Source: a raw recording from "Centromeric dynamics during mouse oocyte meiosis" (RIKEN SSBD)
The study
Confocal time-lapses of mouse oocytes in meiosis, on SUMO, PIAS ligases (SUMO E3 ligases), Sgo2 and PP2A at centromeres, and on centromeric cohesion.

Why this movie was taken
It is one of several recordings of oocytes expressing mNeonGreen-PIAS1-CENP-C; others express mNeonGreen-CENP-C without PIAS1, presumably as the control. CENP-C is a centromere protein, so the fusion was probably designed to bring PIAS1 to centromeres; the record does not say so. Green is the fusion; magenta is H2B-mCherry (chromosomes). There is one fluorescence panel and no transmitted light. Each frame is a maximum projection of 10 planes 2.7 µm apart, so depth is lost and objects at different heights can overlap. Scale 0.068 µm per pixel, field 30 µm. 40 frames, about 20.1 min apart, from 0 to 782.2 min; 21 are missing and black, so events may fall in gaps. The meiotic stage at the first frame is not recorded, and no treatment is stated. Whole-field jumps are probably microscope re-centring. Images are smoothed, gamma 0.8, with one fixed contrast per channel; bleaching is uncorrected, so brightness changes need caution.

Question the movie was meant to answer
In an oocyte expressing this fusion, where is the green signal relative to the chromosomes, and how do the signal and the chromosomes' arrangement behave over time?

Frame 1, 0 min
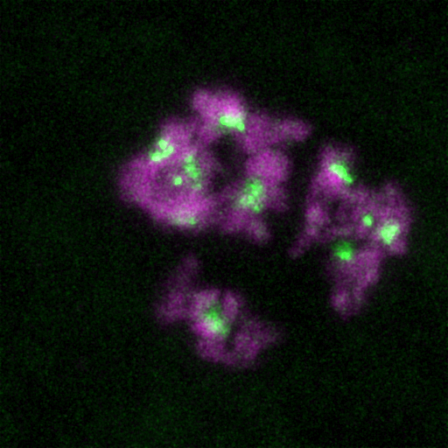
A mouse oocyte enters meiosis I with 20 bivalents, each a pair of homologous chromosomes held together by crossovers and by cohesin along the arms. Mouse centromeres lie near the chromosome ends, and CENP-C sits there as a platform on which the kinetochore is built. In normal meiosis I, sister kinetochores act together, the spindle aligns the bivalents, and separase cuts arm cohesin, while Sgo2-PP2A protects centromeric cohesin until meiosis II. PIAS1 attaches SUMO to proteins, so tethering it to CENP-C probably tests whether excess SUMOylation at centromeres disturbs this machinery; SUMO itself is not imaged here.

The oocyte is probably at, or just past, nuclear envelope breakdown. H2B-mCherry shows lacy, partly condensed chromatin in several territories spread over about 20 µm, without separate compact bivalents. In other oocytes of this set, an intact nucleus holds a pool of the fusion brighter than the cytoplasm; here the spaces between territories are no brighter than the cytoplasm outside, so that pool has probably already dispersed. The fusion is concentrated on the chromatin as tight groups of dots, consistent with centromeres gathered at shared blocks of pericentromeric heterochromatin, and also coats the rest of the chromatin more weakly. There are far fewer groups than the 40 centromere pairs expected, which fits clustering, although projection also merges dots. Without transmitted light or an envelope marker, the stage remains an inference.

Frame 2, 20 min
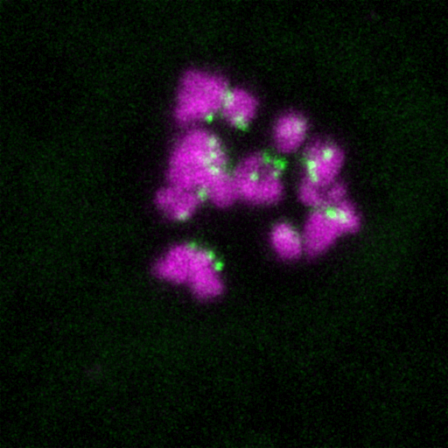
The oocyte is probably in the first minutes of prometaphase I, with its chromosomes still condensing. In 20 minutes the lacy chromatin territories have become smooth, dense bodies, and the whole set has drawn in from about 20 to 14-16 µm across. H2B-mCherry is brighter, as expected when the same DNA is packed into less volume. Condensin probably drives the compaction. Two bodies stand apart and could be single bivalents, but the rest are merged or overlapping in projection.

The centromere clusters are breaking up: the large patches of fusion are now smaller dots, singly or in short rows. Many lie on the chromatin edge facing the middle of the group, as if centromeres were turned inward. In other mouse oocytes, microtubules gather among the chromosomes after envelope breakdown, which could explain this, but no spindle is labelled here. The fusion remains centromere-like. Its total signal over the set has roughly halved, because the patches have shrunk and the weak coat over the rest of the chromatin is fading, while the brightest dots stay bright. Loss of loosely bound fusion into the cytoplasm would fit; bleaching and depth are alternatives.

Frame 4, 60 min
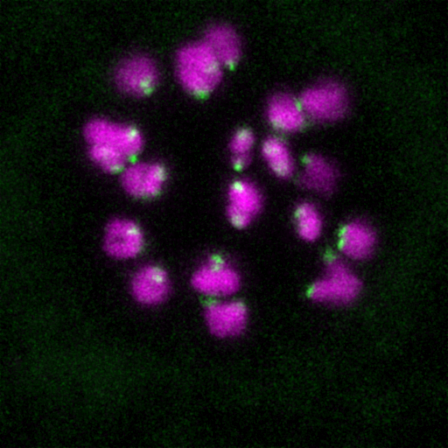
The bivalents have separated and been pushed outward, probably by a growing ball of microtubules in early prometaphase I. The merged chromatin of 20 min has resolved into about 18-20 compact bodies, close to the 20 bivalents expected, and the set has widened to about 20 µm. Most now form a rough ring around a nearly chromatin-free centre. In other mouse oocytes, chromosomes spread over the surface of the early spindle and form a belt before aligning; this layout resembles that, although no spindle is labelled and projection flattens it.

The fusion still marks centromeres. On many ring bivalents its dots face inward, strengthening the earlier impression and consistent with kinetochores facing central microtubules. A few bivalents inside the ring are elongated, with dots at both ends about 2-2.5 µm apart, as expected for homologous centromeres turned in opposite directions and perhaps under early tension. So the fusion has not prevented individualisation. The missing 40-min frame hides the sequence.

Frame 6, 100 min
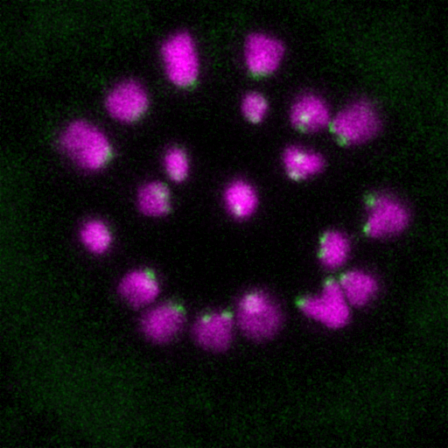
The oocyte still appears to be in prometaphase I. Its bivalents have spread further apart around what is probably an enlarging ball of microtubules. H2B-mCherry now resolves 20 bodies, matching the expected 20 bivalents and suggesting that the homologues remain joined. The ring has widened from about 20 to 23 µm in one direction, its centre is emptier, and several bivalents inside it may lie above or below a spindle flattened by projection.

The fusion remains at centromeres, and the inward orientation is clearer. Several ring bivalents carry two dots about 1.5-2 µm apart on their inner edge, with the chromatin bulging outward. This is probably both homologous centromeres held at the spindle surface with arms outside, as in the prometaphase belt of other mouse oocytes. The inner bivalents no longer show crisp dots at both ends, so the early tension suggested at 60 min is not strengthened. No plate has formed. Many dots are dimmer, which could reflect bleaching, depth or loss of the fusion.

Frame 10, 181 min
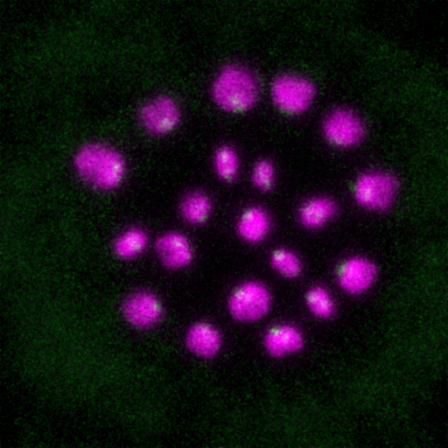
The bivalents are probably moving from a prometaphase belt toward a metaphase I plate seen end-on, down the spindle axis. All 20 bodies remain distinct, so there is no sign that homologues have separated. They now form a more even disc: about 12 make an outer ring and 8 lie inside, with several of the smallest bodies in the interior. The set kept its size to 120 min and has since drawn in by about 12%, so congression began in the hour hidden by missing frames.

Most bodies are now rounded. Fusion dots lie over the chromatin or only slightly on its inward side: their mean inward offset on the outer bivalents has fallen from about 1.1 µm at 100 min to 0.7 µm. Most bodies still show two dots, but only about 1 µm apart in projection and with little common direction, as expected if homologous centromeres are turning to face poles above and below. Weaker kinetochore pulling or bleaching could give a similar picture. This weakens my 100-min reading: without depth, a plate cannot be excluded, and inner bivalents need not lie above or below the spindle.

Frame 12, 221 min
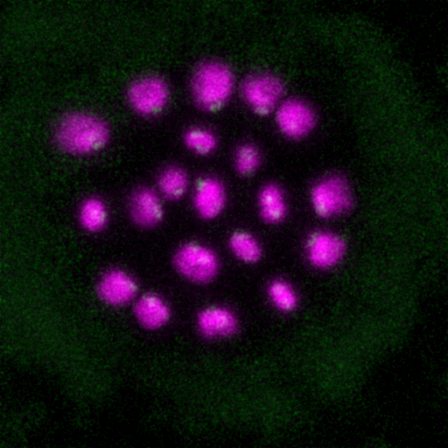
The oocyte is still holding its bivalents in a late prometaphase-like or end-on metaphase I arrangement, and they are packing closer together. All 20 bodies remain distinct, so there is no anaphase. This is not evidence of delay: if the envelope broke down around the first frame, anaphase I normally comes hours later in mouse. The set has narrowed from about 22 to 20 µm across. Several neighbouring pairs have closed from roughly 4-6 to 3 µm centre to centre, although tilting could contribute.

The bivalents keep their neighbours but are not locked in place. Two inner ones have turned through a large angle, consistent with swivelling on attached microtubules or with still unstable attachments.

The fusion remains in centromere-like dots. A few ring bivalents still show small tips facing inward, but the average inward offset has fallen further, from about 0.7 to 0.5 µm, and paired dots are slightly further apart. This supports my 181-min idea that centromeres are leaving the inward-facing belt position and turning toward opposite poles.

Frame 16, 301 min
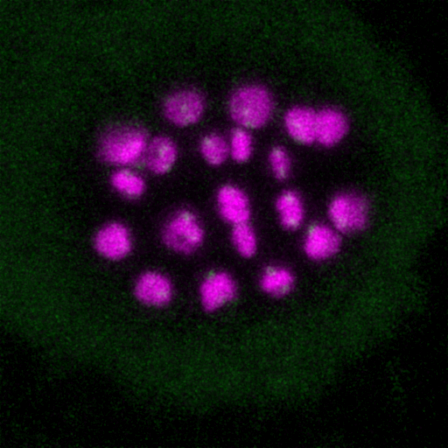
The oocyte is still in meiosis I before anaphase and is gathering its bivalents more tightly, as expected when kinetochore attachments mature and the spindle draws chromosomes toward a plate. All 20 bodies can still be counted, and the set has narrowed from about 20 × 19 to 18.5 × 15.5 µm. Several neighbours now touch in projection, which need not be real contact.

The narrowing is uneven, so the disc may be tilting as well as compacting. Several inner bivalents are elongated roughly along the shorter dimension; in other mouse oocytes, inner bivalents stretch before outer ones (PMC12457643). The fusion is weak, but nearly every bivalent now resolves into two faint dots about 1.3 µm apart, and most pairs point in a similar direction. This is good support for my 181-min idea of bi-orientation, on a spindle now partly tilted, though no spindle is labelled. About five hours after probable envelope breakdown, this is not evidence of delay.

The cytoplasmic haze in the fusion channel has gathered into a shell around the clear chromosome region, roughly 3-7 µm beyond the set, while thinning farther out. Mitochondria form such a layer around the meiosis I spindle in other mouse oocytes (PMC6959240), so organelles may carry this signal. The missing frames hide how steadily compaction proceeded.

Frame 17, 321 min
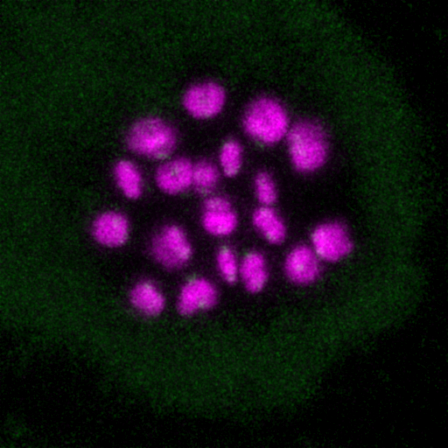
The oocyte remains in meiosis I before anaphase, and its bivalents have moved as one connected set. Most keep their neighbours while the whole group turns by no more than about 10° around its centre. A shared spindle would hold them together in this way; a small turn of the whole oocyte could look the same. I count 19 bodies, but two bivalents that touched at 301 min now probably overlap as one large body, so nothing suggests that homologues have separated.

More bivalents are now elongated along a similar axis. One at the ring's edge has swung toward it, and another that was rounded has lengthened. Nearly every body carries two faint fusion dots, now about 1.7 µm apart instead of 1.3, and the pairs lie strikingly parallel. Homologous centromeres are therefore very probably bi-oriented across the set on one tilted spindle. Wider spacing could mean more tension, or only a spindle lying flatter in the image.

The set measures about 17.5 × 16 µm and has still tightened, by about 7% in radius, so compaction continues. The fusion dots remain centromere-like but weak.

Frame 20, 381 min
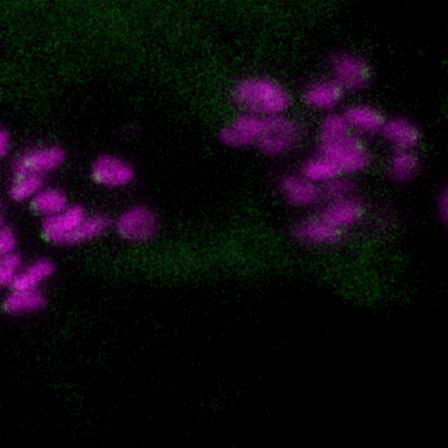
The oocyte has entered anaphase I, and its homologous chromosomes are being pulled apart. The single set of bivalents is now two groups, their visible parts centred at least 19 µm apart with a chromatin-poor gap between them. I count about 25 bodies, more than 20 bivalents could supply even though some overlap and one group is cut off by the field edge. Separase has therefore probably cut arm cohesin, within the 60 minutes hidden by missing frames.

On many bodies the fusion marks the end facing away from the gap, in opposite directions in the two groups. Centromeres lead and arms trail, as expected for kinetochores pulled poleward; this strongly supports the earlier reading of bi-orientation. The spindle axis now lies more in the image plane, and the haze outlines an elongated clear zone between the groups, as a spindle region would.

The groups are loose, with several bodies trailing toward the gap. One more piece of chromatin enters at the field edge, well ahead of the complete group; it could be a leading chromosome or belong to something outside the field. This could be uneven segregation or a mid-anaphase snapshot. Anaphase began by 381 min, roughly six hours after probable envelope breakdown, so the fusion has caused no obvious arrest. No polar body is clear yet.

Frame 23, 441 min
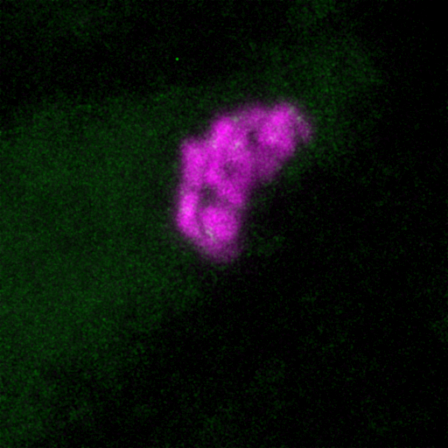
The oocyte has probably finished anaphase I, and the one chromosome set in view has gathered into a compact telophase I-like mass. The loose group of separate chromosomes at 381 min is replaced by a curved cluster about 11-12 µm long and 5-7 µm wide, with only small gaps inside. In other mouse oocytes, chromosomes clump after anaphase I as spindle forces relax and before the meiosis II spindle forms, usually without a full interphase nucleus. H2B-mCherry looks brighter than at 381 min, but has only returned to its level before anaphase, so it says little about packing; the anaphase chromosomes may simply have lain out of focus.

The partner set is probably outside the field after re-centring. I cannot tell whether this set belongs to the oocyte or the polar body, and a failed division that reunited both sets is possible but less likely. No straggler lies near this set, so the looseness at 381 min was probably a mid-anaphase snapshot.

A few weak fusion dots persist on the mass, but they no longer all mark one face, so poleward pulling has probably eased. Individual chromosomes cannot be counted.

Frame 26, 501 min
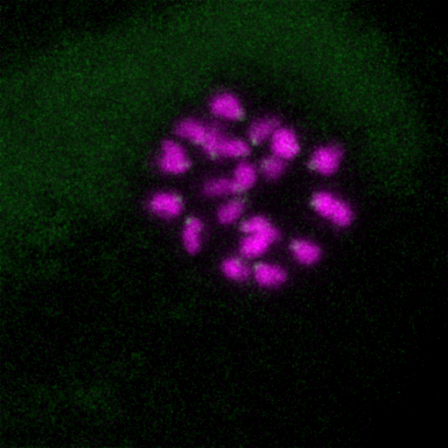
The chromosomes have re-individualised and are probably in prometaphase II. Within 60 minutes, partly hidden by missing frames, the compact mass has opened into a loose disc about 14 × 13 µm across. I count about 19 bodies, some touching, close to the 20 dyads (each a pair of sister chromatids) expected after one meiosis I division. This makes a failed division with both sets reunited unlikely, and there is no sign of 40 separate chromatids. The dispersal also favours an oocyte set re-engaging a spindle, although a polar body set is not excluded.

On most outer dyads the fusion marks the inward end, with arms pointing outward. Mouse centromeres are near-terminal, so this probably reflects kinetochores gathered toward a new spindle, seen end-on or still poorly bipolar. Sister centromeres are not resolved as separate, which fits surviving centromeric cohesin, the pool Sgo2-PP2A normally protects. The fusion has therefore not obviously abolished that protection, though the closest sister dots would not be resolved here.

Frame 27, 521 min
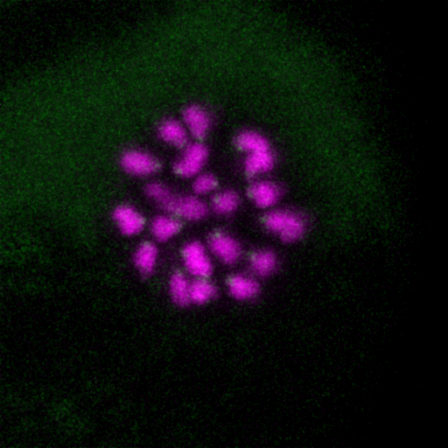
The dyads are still in a prometaphase II-like or end-on metaphase II arrangement, now more clearly individual and arranged as a rosette. The set has kept its size, about 13-14 µm across, so the expansion after telophase has probably ended. The chain of merged bodies at 501 min has opened into separate dyads. I count about 20-21 bodies, taking a curved one with a fusion dot at each end as two touching dyads. This supports one set of 20 dyads better than the earlier count of 19, although overlaps leave an error of one or two.

The fusion still marks the inward end of most outer dyads, with arms radiating outward. A spindle seen along its axis would give this layout, and so would kinetochores gathered around a poorly bipolar one; no spindle is labelled to decide. Most dyads show only one dot or a small patch, with no widespread sister separation, so centromeric cohesion appears to persist.

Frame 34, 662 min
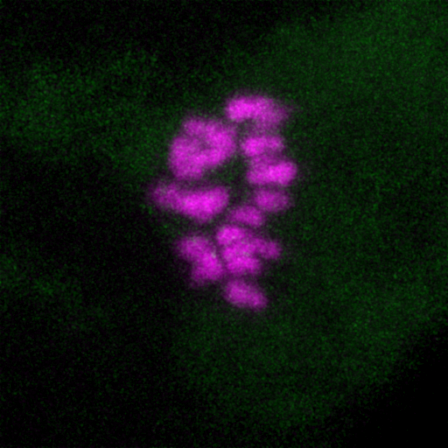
The dyads have probably tilted or gathered toward a metaphase II plate, the stage at which mouse oocytes normally arrest until fertilisation. At 582 min the set was still an open disc, about 13-14 µm across, with one dyad standing apart. By 662 min it has become an elongated set about 14-15 µm long and up to 9-10 µm wide, so the change came in these last 80 minutes. Along one side, several bodies are stacked with their long axes across the set, as expected for dyads on a spindle seen obliquely. The other side is merged, and a ring-like body there is probably several dyads overlapping around a small gap. The set is still broad and irregular, so incomplete alignment is equally possible.

Only about 14-16 bodies can be separated, which fits overlap better than chromosome loss. Nothing shows a split into two sets or many extra small bodies, so there is no sign of anaphase II or widespread sister separation.

Most of the fusion's centromere dots had already become hard to see by 582 min, and a few persist at 662 min, mainly where the cytoplasmic haze is thin. Haze now overlies the chromosomes and masks weak dots in projection; bleaching, depth or real loss of the fusion may add to this. Centromere orientation and sister cohesion can no longer be judged from it.

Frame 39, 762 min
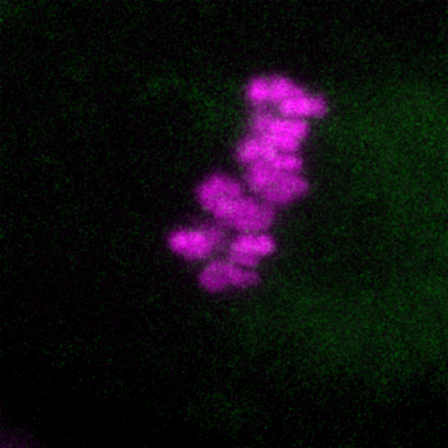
The dyads have probably come closer to a metaphase II plate, now viewed nearly edge-on. The set keeps its length of about 15 µm, but its width has fallen from 9-10 µm to about 5 µm over one half and 6-7 µm over the other. Several dyads lie across this band, as expected on a spindle running across it. The set was still broad and irregular at 722 min, so most narrowing came in the last 40 minutes; that could be alignment, or a plate turning edge-on. The wider half is stepped, with one body off to the side, so alignment is incomplete or the plate is bent.

Only about 12-14 bodies are separable, because of overlap, and no split suggests anaphase II. Faint H2B-mCherry now enters at the field corner, roughly 17 µm from the nearest part of the plate. It may be the partner set in the first polar body, but its identity is unproven.

At 722 min the fusion still marked about eight dots where the haze is thin, so it had not left every centromere. At 762 min no clear dots remain, so sister cohesion and centromere orientation stay unreadable.

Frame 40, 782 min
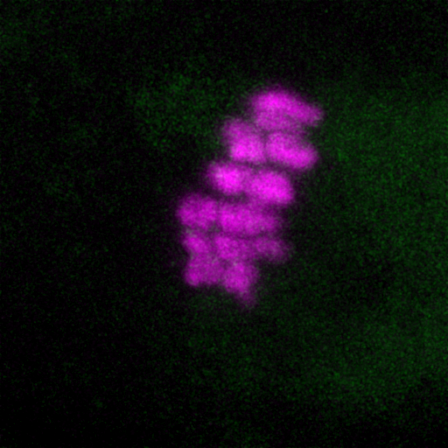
The dyads have probably become better aligned on a metaphase II plate seen nearly edge-on, though still not tightly. The stepped band of 762 min has straightened and the outlying body is back in line, as expected if kinetochore pulling evens out dyad positions. The length is still about 15 µm, but the width is now a more uniform 6 µm. The formerly narrow half has widened, so plate rotation probably contributes.

Many bodies now lie as side-by-side pairs across the band, about 3 µm centre to centre. These could be the splayed sister arms of single dyads, or different dyads overlapping in a tilted plate. Early sister separation would look similar, but no continuous gap divides the set, so anaphase II is not supported.

The fusion shows only diffuse haze, with no clear centromere dots, so sister cohesion stays untested. The possible polar body chromatin has left view. Recording ends with meiosis I completed and no visible exit from meiosis II.

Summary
A mouse oocyte carries 20 bivalents. Spindle microtubules pull on their kinetochores while cohesin holds homologues, then sisters, together. At 0 min the chromatin was partly condensed and centromeres were clustered, probably at or just after nuclear envelope breakdown. By 20 min it was compact. Bivalents individualised by 60 min and formed a belt about 23 µm wide at 100 min, many with centromeres facing inward. From 120 to 321 min the 20 bivalents drew together by about a third in radius. The inward bias of their centromeres faded, and paired dots spread apart along one shared axis, so they very probably bi-oriented on a spindle seen end-on and then tilted. Between 321 and 381 min homologues began separating, with centromeres leading, so arm cohesin had probably been cut. The set in view clumped by 441 min, then reopened into about 20 dyads at 501-521 min, consistent with prometaphase II. It was still an open disc at 582 min, and by 782 min formed a band about 15 × 6 µm, probably an imperfect metaphase II plate. No anaphase II was seen. Spindle and polar body were not labelled, so stages are inferred from chromosome arrangement.

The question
The movie answers this partly. The fusion marks centromere-like sites: clusters at 0 min, when it also weakly coats the rest of the chromatin; dots on individual bivalents at 60-100 min; two per bivalent, nearly parallel, at 301-321 min; poleward ends at 381 min; and mostly inward ends of dyads at 501-521 min. The dots lose most of their brightness between 60 and 321 min, before anaphase, and after 521 min haze overlying the set hides many of those left; about eight were still visible at 722 min. The chromosomes congress, separate homologues and reach a metaphase II-like band, so the fusion caused no obvious meiosis I arrest or wholesale premature separation. Subtle delay, missegregation and SUMO changes are not tested. Of three CENP-C-only oocytes viewed, one divided and two still held bivalents at the end, too few to say what PIAS1 does to timing.

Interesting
1. The fusion's centromere dots fade by about three-quarters from 60 to 321 min, against roughly 10-20% over similar times in two same-date CENP-C-only oocytes. Two other PIAS1-CENP-C oocytes also fell close to background after anaphase I, whereas the dividing control kept clear dots. The PIAS1 fusion may be held less stably or lost faster, and bleaching alone is a weaker explanation. Expression level, illumination and stage were not matched. Confidence is moderate for the difference and low for its cause. Measure photobleaching recovery and dot-to-cytoplasm ratios at matched expression.

2. The haze condenses into a shell 3-7 µm beyond the chromosomes by 301-321 min and leaves the chromosome region clear. Mitochondria surround the meiosis I spindle in other mouse oocytes (PMC6959240), so it may be organelle autofluorescence or fusion on organelles. Confidence is high for the pattern and low for its cause. Label microtubules and mitochondria, image uninjected oocytes, then briefly depolymerise the spindle with nocodazole.

3. Several of the smallest bivalents lie inside the ring at 181 and 321 min. Size-dependent forces could sort them, although tilt affects apparent size. Confidence is moderate for this oocyte. Measure bivalent volume and radial position in 3D across many control and fusion oocytes, with chromosome-specific labels.

